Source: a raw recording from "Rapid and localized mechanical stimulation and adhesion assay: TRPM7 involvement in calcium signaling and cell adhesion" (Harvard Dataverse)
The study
The authors briefly vibrate a soft gel beside human umbilical vein endothelial cells (HUVECs) with a glass probe and record intracellular calcium. One series varies the gel coating, another compares TRPM7 siRNA with non-targeting siRNA; adhesion is measured separately.

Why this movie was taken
It is one of many single-field recordings, collected to compare calcium before and after stimulation between conditions. It belongs to the coating series, in the fully treated control (20 kPa polyacrylamide, Sulfo-SANPAH-activated, fibronectin-coated; no siRNA). Left: DIC. Right: same field, YPet/ECFP ratio of the Cameleon calcium sensor (higher = more calcium), log colour scale: blue 1.5 or less, cyan 2.0, green 2.7, yellow 3.7, red 5 or more. Brightness follows sensor fluorescence; colour in dim areas is unreliable. 40x widefield, 37 °C; pixel size not recorded (about 0.4 µm, inferred). 21 unevenly spaced frames over 502 s: frames 1-6 every 30 s (0-150 s), a pause, frames 7-15 about 4-10 s apart (252-322 s), then every 30 s. The stimulus (about 207 Hz, probe about 6 µm from the cell edge) fell in the pause; it was not filmed and the probe's position was not logged. Fluorescence was smoothed and background-subtracted, without bleach or drift correction.

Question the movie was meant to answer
Does the calcium ratio in this cell differ before and after the vibration, and if so when and where?

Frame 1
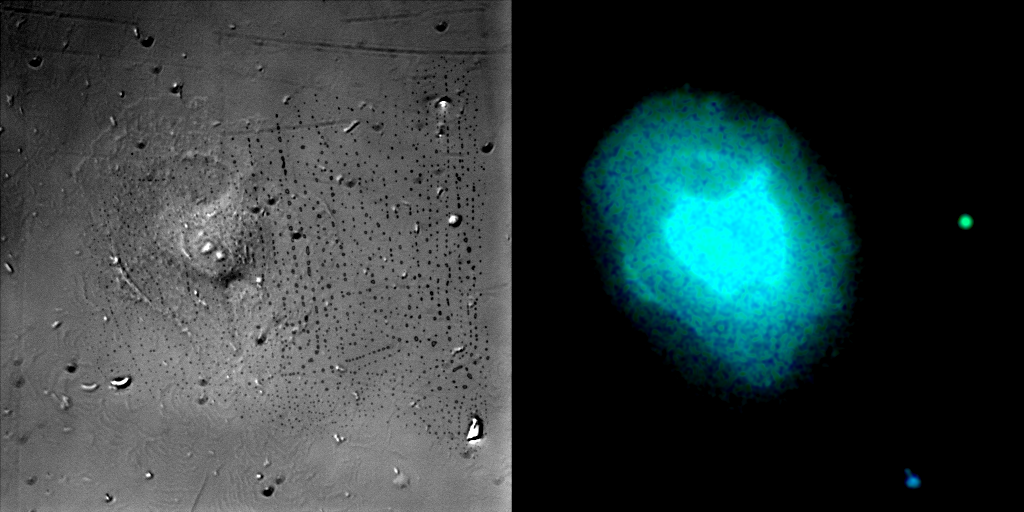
This isolated endothelial cell is held on the soft gel by integrins gripping fibronectin, linking the substrate to its actin cytoskeleton. HUVECs normally keep cytosolic calcium near 100 nM with pumps that push it out of the cell or into the ER. From other work, pulling on such adhesions can open stretch-sensitive channels, with TRPM7 the candidate tested in this study, and the entering calcium may be amplified by IP3-driven ER release. Cameleon reports the result: calcium-bound calmodulin folds onto its partner peptide, bringing ECFP and YPet closer and raising the FRET ratio. The experiment asks whether vibration carried through the gel triggers that chain when adhesion is intact.

Now the cell appears to be at rest. The ratio sits near 2 across the thick centre, where the signal is most reliable, with no hot spot or wave; the mottling in the thin periphery is probably noise from scarce sensor. The central brightness reflects more sensor in a deeper cell body, not more calcium. A dimmer oval beside it matches a smooth oval in DIC and is probably the nucleus, from which a cytosolic Cameleon would be largely excluded. The cell is broadly spread, consistent with firm adhesion. One frame cannot show whether this baseline is steady, and the ratio is not calibrated to concentration.

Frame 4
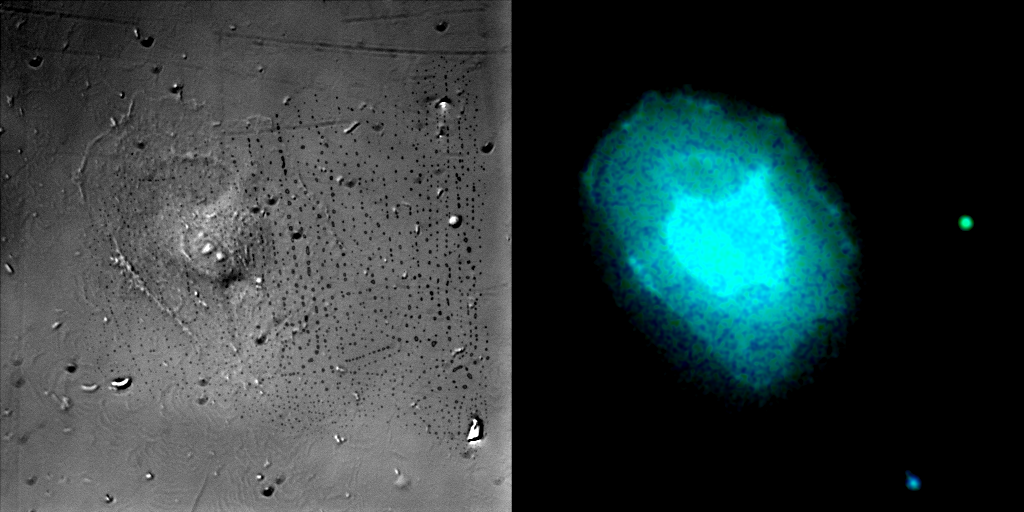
The cell holds its calcium at rest while remodelling its margin. By the background's 30 s schedule this fourth frame is nearer 90 s than the labelled 75 s, still before the vibration. The ratio over the thick cell body remains near 2, so pumps and leaks appear balanced, with no spontaneous transient in the frames sampled. A brief low-to-high ratio tilt across the cell, two frames after the start, was probably channel misregistration, because the debris beside the cell split the same way and both recovered.

The periphery is less quiet. Beyond the nucleus, a faint marginal line grows into a raised ridge in DIC. Along the flank, a ridge already present at the start slides inward by roughly 3-4 µm on the inferred scale, while the dim margin outside it draws in by about 2 µm. Narrow sensor-rich rims appear at several edges without a clear ratio rise. The ridges are probably ruffles: Rac- and Arp2/3-driven actin lifts and folds the lamella, deepening the cytoplasm there, and rearward actin flow carries the fold inward. Along the flank, edge retraction probably adds to the thickening. Such remodelling before stimulation means that later edge changes cannot automatically be credited to the vibration.

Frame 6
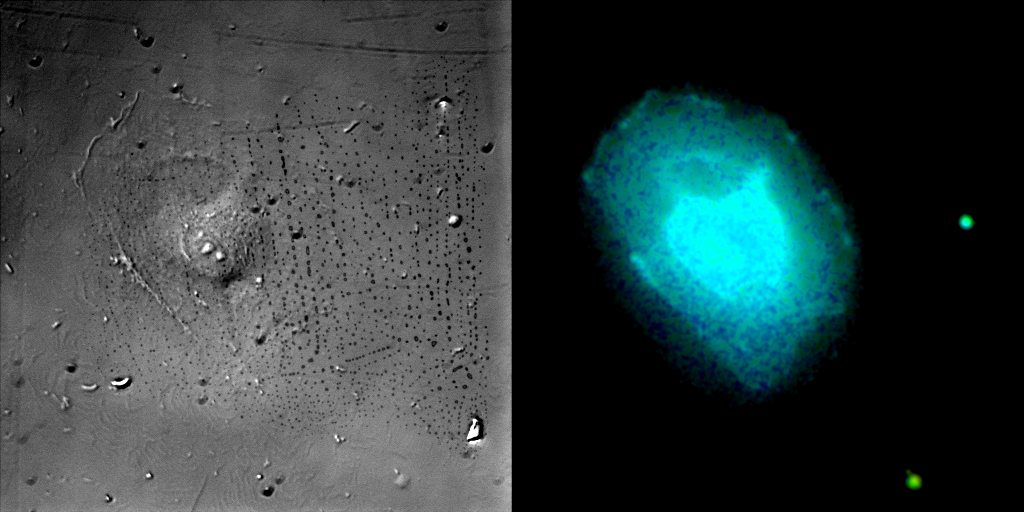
The cell reaches the end of its baseline still holding calcium near rest. This sixth frame is about 150 s by the background's schedule, the last before the vibration. The ratio across the thick cell body stays close to 2, and its slight shifts are no larger than frame-to-frame flicker, so there is still no sign of net entry or ER release. Brief events between samples could have been missed. A debris particle outside the cell jumps in ratio, so an isolated small change need not mean calcium.

The margin keeps remodelling. The separate ridges beyond the nucleus and along the flank now nearly join in DIC, and the flank ridge coincides with a sharper sensor-rich streak at an unchanged ratio. The margin outside this streak draws in by a further 1 µm or so, yet dim sensor still extends beyond it, so the flank is probably both retracting and folding its upper surface, although out-of-focus light could contribute. Branched actin assembly and contraction probably share the work, apparently without a cell-wide calcium rise.

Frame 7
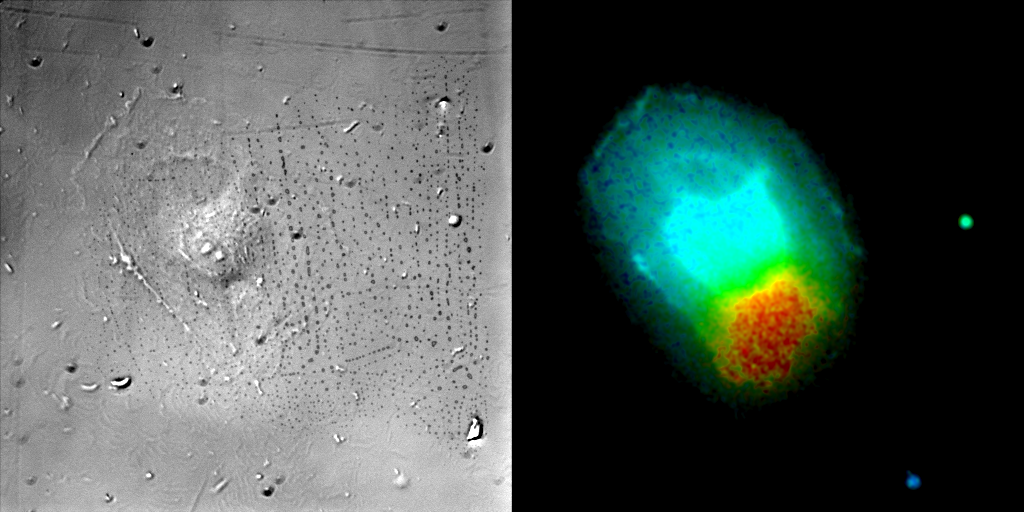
Calcium has surged at one end of the cell while the rest stays near baseline, so this is a local response. By the background's schedule this frame is at about 252 s, just after the unfilmed vibration. The ratio reaches about 4.4 across the thin pole opposite the probable nucleus, with flecks near 5, and falls to about 2.2 over roughly 20 µm on the inferred scale. The near edge of the thick cell body is lifted to about 2.4; most of the body and the far lamella remain near 2. This far exceeds baseline flicker, and channel misregistration would not produce such a confined patch.

Stretch-gated channels probably opened where strain was highest, perhaps nearest the probe, though its position is unknown. IP3-driven ER release could be amplifying the entry; buffers, pumps and mitochondria would slow its spread. Membrane damage could also admit calcium, but the outline is intact and sensor is retained. One frame cannot tell an advancing wave from a confined or retreating rise.

The ridge beyond the nucleus has flattened only at its end toward the flank; the rest of it and the flank ridge persist, outside the calcium-rich zone. The margin there has edged outward by about 2 µm since the last baseline frame.

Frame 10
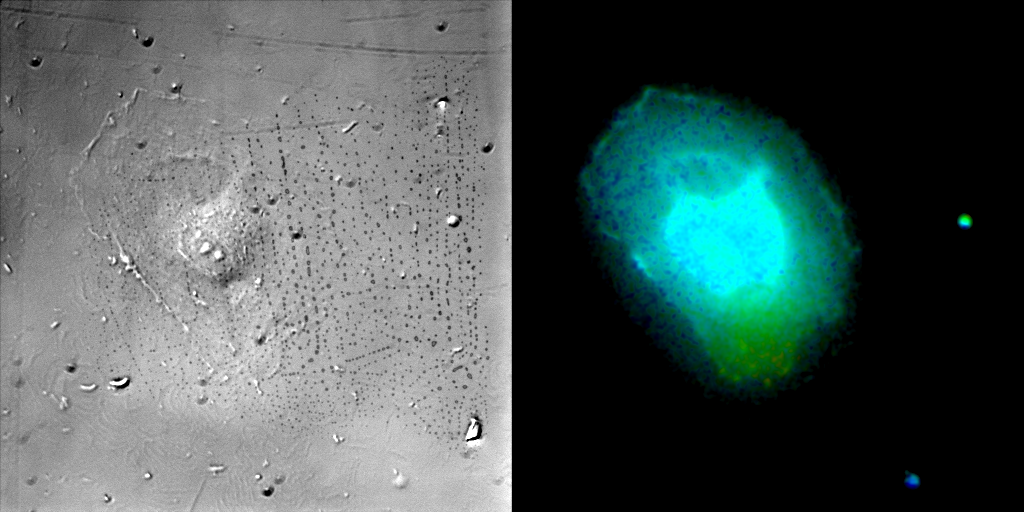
The cell's calcium surge spreads a little further, then collapses, so this is a brief local transient and not a cell-wide wave. By the background's schedule the interval lasts about 22 s. Within the first 4 s the high-ratio zone grows by about a quarter, across the pole toward the flank opposite the ridge, where the ratio climbs from about 2.3 to 2.8, and the adjoining edge of the cell body reaches about 2.6. About three quarters of the pole's rise is then lost in the next 18 s, leaving a residue near 2.7 at the distal pole, while the far lamella stays near 2 throughout.

Calcium probably diffused a short way from its source before buffers, PMCA, SERCA and mitochondria overtook a waning supply. Any IP3-driven release evidently did not become self-propagating. The last residue lies at the pole, perhaps closest to the source. Such rapid recovery argues against a lasting membrane tear, though not one that quickly resealed. The thick body as a whole rose by only about a tenth and is back at its baseline by the end of the interval.

The far margin's ridge now nearly joins the flank ridge, outside the former calcium-rich zone.

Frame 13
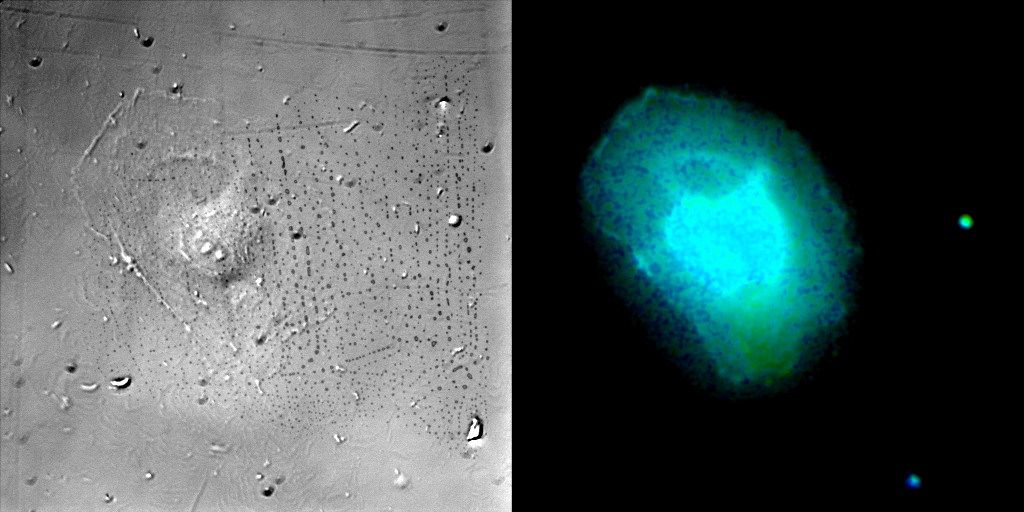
The cell clears most of what remained of its calcium surge, then settles on a low plateau instead of returning to rest. Over roughly 30 s by the background's schedule, the distal pole falls from about 2.7 to 2.3 and loses its highest flecks. Nearly all of that fall comes in the first 20 s; between the last two frames the pole does not fall further, still about a tenth above its pre-vibration value. The elevated patch shrinks from both sides and from the cell body toward the distal edge, while the body and far lamella stay near 2.

Pumps probably slow as calcium falls toward rest, but a level that stops falling suggests that a small supply now balances them: continuing entry, or mitochondria handing back calcium taken up during the peak. Slow sensor unbinding could stretch a tail but would not by itself hold it level. The remnant may mark the side nearest the source, or simply where clearance is slowest.

The margin keeps remodelling: the ridge beyond the nucleus sharpens, the flank ridge persists, and short folds become clearer in DIC beside the shrinking calcium zone. Calcium could have promoted these folds through actin or myosin, but ruffling before the vibration makes that link uncertain.

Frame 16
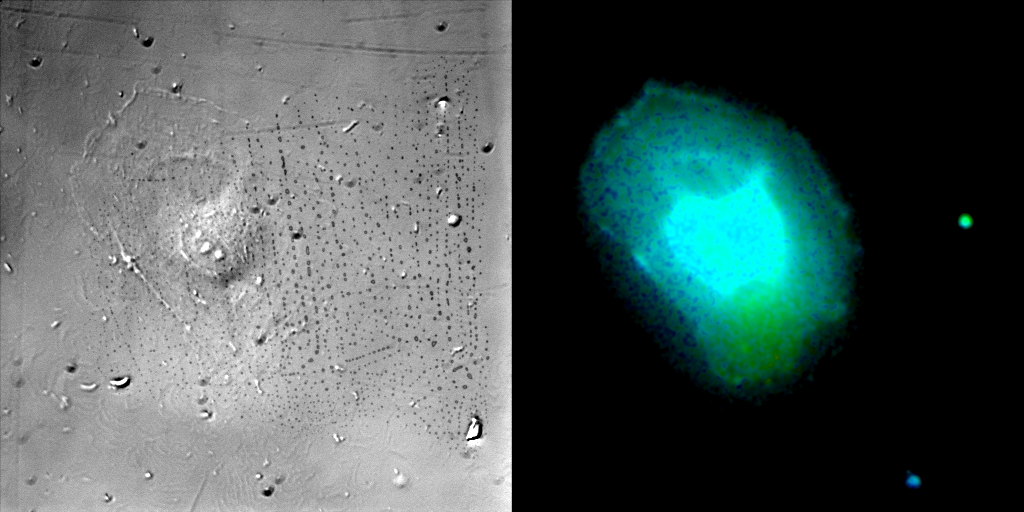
The cell's calcium rises again at the same pole, without a recorded second stimulus. The pole first holds its plateau, at about 2.2 and still above rest. Then, across the final gap of about 30 s (the current frame is near 352 s by the schedule), it climbs to about 2.4, with a local maximum near 2.6, and the elevated patch roughly doubles in area, widening back to the edge of the thick cell body. The far lamella stays near 2, and the cell body lifts by only about one per cent.

This second rise is much weaker than the first, about a fifth of its size above baseline, and its onset fell between samples. Calcium supply must again exceed clearance there: perhaps store-operated entry after ER depletion, a new IP3-driven release, or channels still responding to strained adhesions. It may also be spontaneous, since another cell on this coating fired twice at one end before any vibration. A leaky, resealing membrane is less likely but not excluded.

Away from this pole, the straight ridge beyond the nucleus breaks into shorter folds while another lengthens along the adjoining margin, so ruffling continues where calcium remains low.

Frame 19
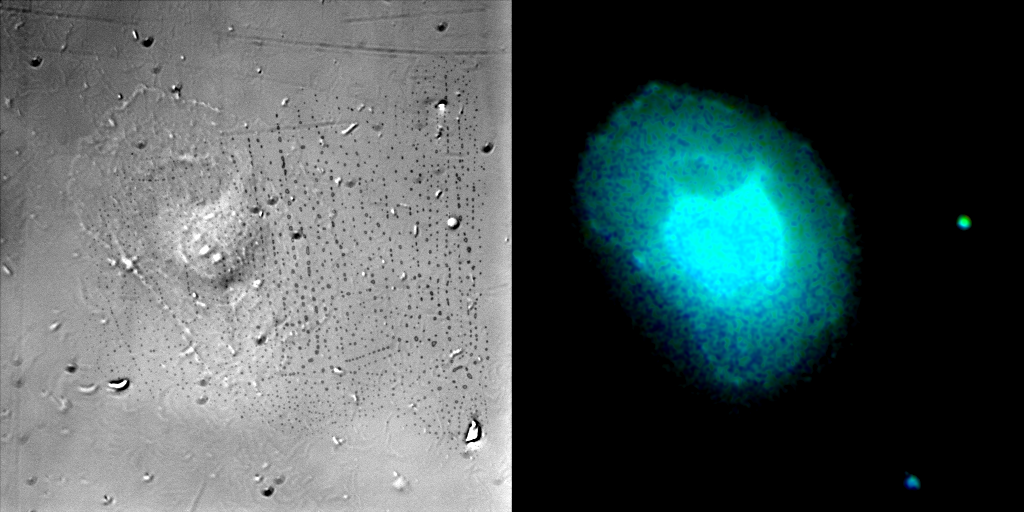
The cell ends its second calcium rise, and the same pole returns to baseline within roughly 90 s (this frame is near 442 s by the schedule). About half of the pole's rise is lost in the first 30 s, from about 2.4 to 2.2. A faint remnant then lingers at the distal edge, still near 2.2 another 30 s later, before falling to about 1.9, its value before the vibration. The thick body and far lamella stay near 2, so the rebound never spread.

Supply has apparently stopped again while pumps catch up, which fits a discrete pulse of channel opening or ER release better than sustained store-operated entry or a persistent leak. The low plateau that followed the first surge is gone as well, so whatever small supply sustained it has ended.

As calcium falls, the pole's margin briefly raises a curved fold with a sensor-rich rim, both weaker by now, though defocus may contribute. Calcium-sensitive actin or myosin could have driven this fold, but ruffling preceded the stimulus and continued in low-calcium regions. The flank ridge persists in DIC, but its sensor-rich streak fades, so the cytoplasm within it is probably thinning.

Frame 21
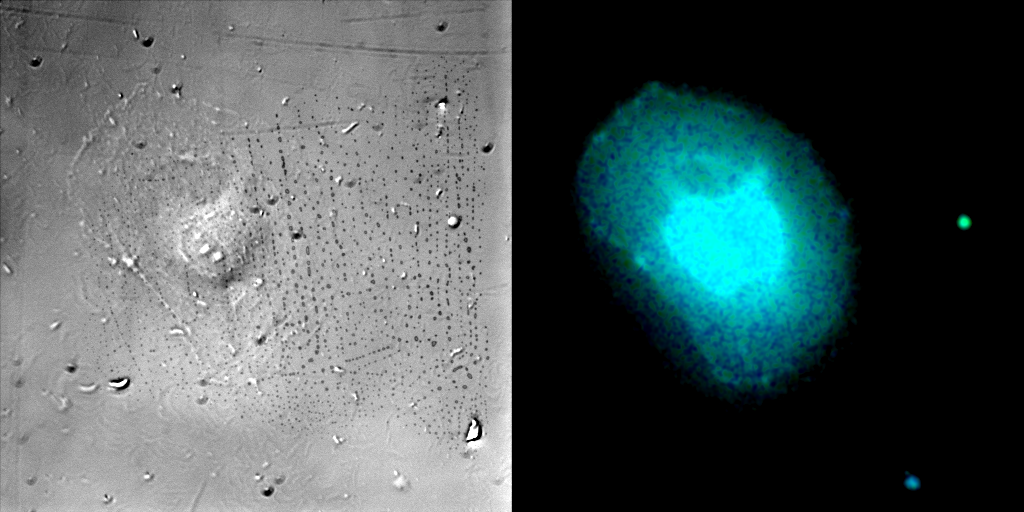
The cell holds its calcium at rest through the final minute, with no third rise. The pole that responded twice stays at 1.9-2.0, its level before the vibration, like the far lamella, and a slight lift in the thick body midway is only about one per cent. Pumps and leaks therefore seem balanced again, arguing against sustained entry or a lasting membrane wound.

Actin remodelling continues without a calcium rise: the ridge beyond the nucleus softens while a fold along the adjoining margin sharpens, and the flank ridge persists.

For this cell, calcium does differ after the vibration, but briefly and at one pole: a strong rise by 252 s, then a much weaker one near 352 s, resolved by about 442 s. The timing suggests a mechanical trigger, but a single cell cannot prove it or separate TRPM7 entry from other channels or ER release.

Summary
Fibronectin-bound integrins probably carry gel vibration into this endothelial cell's cortex, where stretched channels can admit calcium, ER release may add to it, and pumps restore rest. Times follow the background's schedule. From 0 to 150 s the cell held its Cameleon ratio near 2, while probably actin-driven ridges grew beyond the nucleus and slid inward along one flank. By 252 s, after the unfilmed vibration, calcium had surged to a ratio of about 4.4 at the thin pole opposite the probable nucleus. The rise widened by about a quarter within 4 s, fell to about 2.7 by 274 s, then settled by 293 s on a plateau near 2.2, still above rest. The far lamella stayed near 2, so no cell-wide wave was seen. Near 352 s the same pole rose again to about 2.4, returning to baseline by 442 s and staying there to 502 s. Clearance outpaced supply after both rises, though after the first the two seem to have balanced for about 30 s. Ridges elsewhere kept remodelling at low calcium. Over the whole movie the margin beyond the nucleus crept out by about 4-5 µm on the inferred scale, while the ridged flank drew in by about 4 µm, mostly before the vibration.

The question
Yes: the cell's calcium ratio differs after the vibration, but transiently and at one pole. All six baseline frames (labels 0-126 s) stay near 2. The first post-stimulus frame (label 151 s, true time about 252 s) shows about 4.4; label 226 s shows the fading remnant, label 376 s (about 352 s) the weaker rebound, and labels 452-502 s recovery. The movie answers "whether" and "where" clearly, but "when" only partly, because onset fell in the 150-252 s pause and an earlier or higher peak may be missing. It cannot prove that vibration caused the rise, place the probe, or distinguish TRPM7 entry from other sources. Five sister recordings help a little: two of three other fully coated cells rose in the first frame after vibration, one at one end and one throughout, while neither of two uncoated cells did. The third coated cell did not respond, but had fired locally before its stimulus, so spontaneous rises do occur here.

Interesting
First, the same pole rose twice with no recorded second stimulus. The second rise was only about a fifth of the first, but well above baseline flicker; its cause is unknown. The site may be primed for ER release or channel reopening, or active by chance: the non-responding sister cell fired twice at one end, 60 s apart, before vibration. In mesenchymal stem cells, pulling on fibronectin beads triggers TRPM7-dependent ER release, but bovine aortic endothelial cells did not respond that way in calcium-free medium (PMC4337650), and TRPM7 current in HUVECs is reported to be very low (PMC3606311). Faster imaging with calcium-free medium, or with IP3-receptor or store-operated-entry blockers, would separate these.

Second, the rise faded at the thick cell body. Strong clearance, or greater volume per membrane area, could stop it, but widefield averaging might also hide a thin submembrane rise there. I am confident of the confinement in the thin lamella, less so in the body. Confocal imaging with a membrane-tethered sensor, moving the probe around one cell, would test this.

Third, marginal ridges began before stimulation and continued where the ratio stayed near 2. Ruffling may therefore need no large calcium rise, although small local signals could escape detection. Confidence is moderate, since actin was unlabelled. LifeAct imaging with Rac inhibition or BAPTA loading would test it.

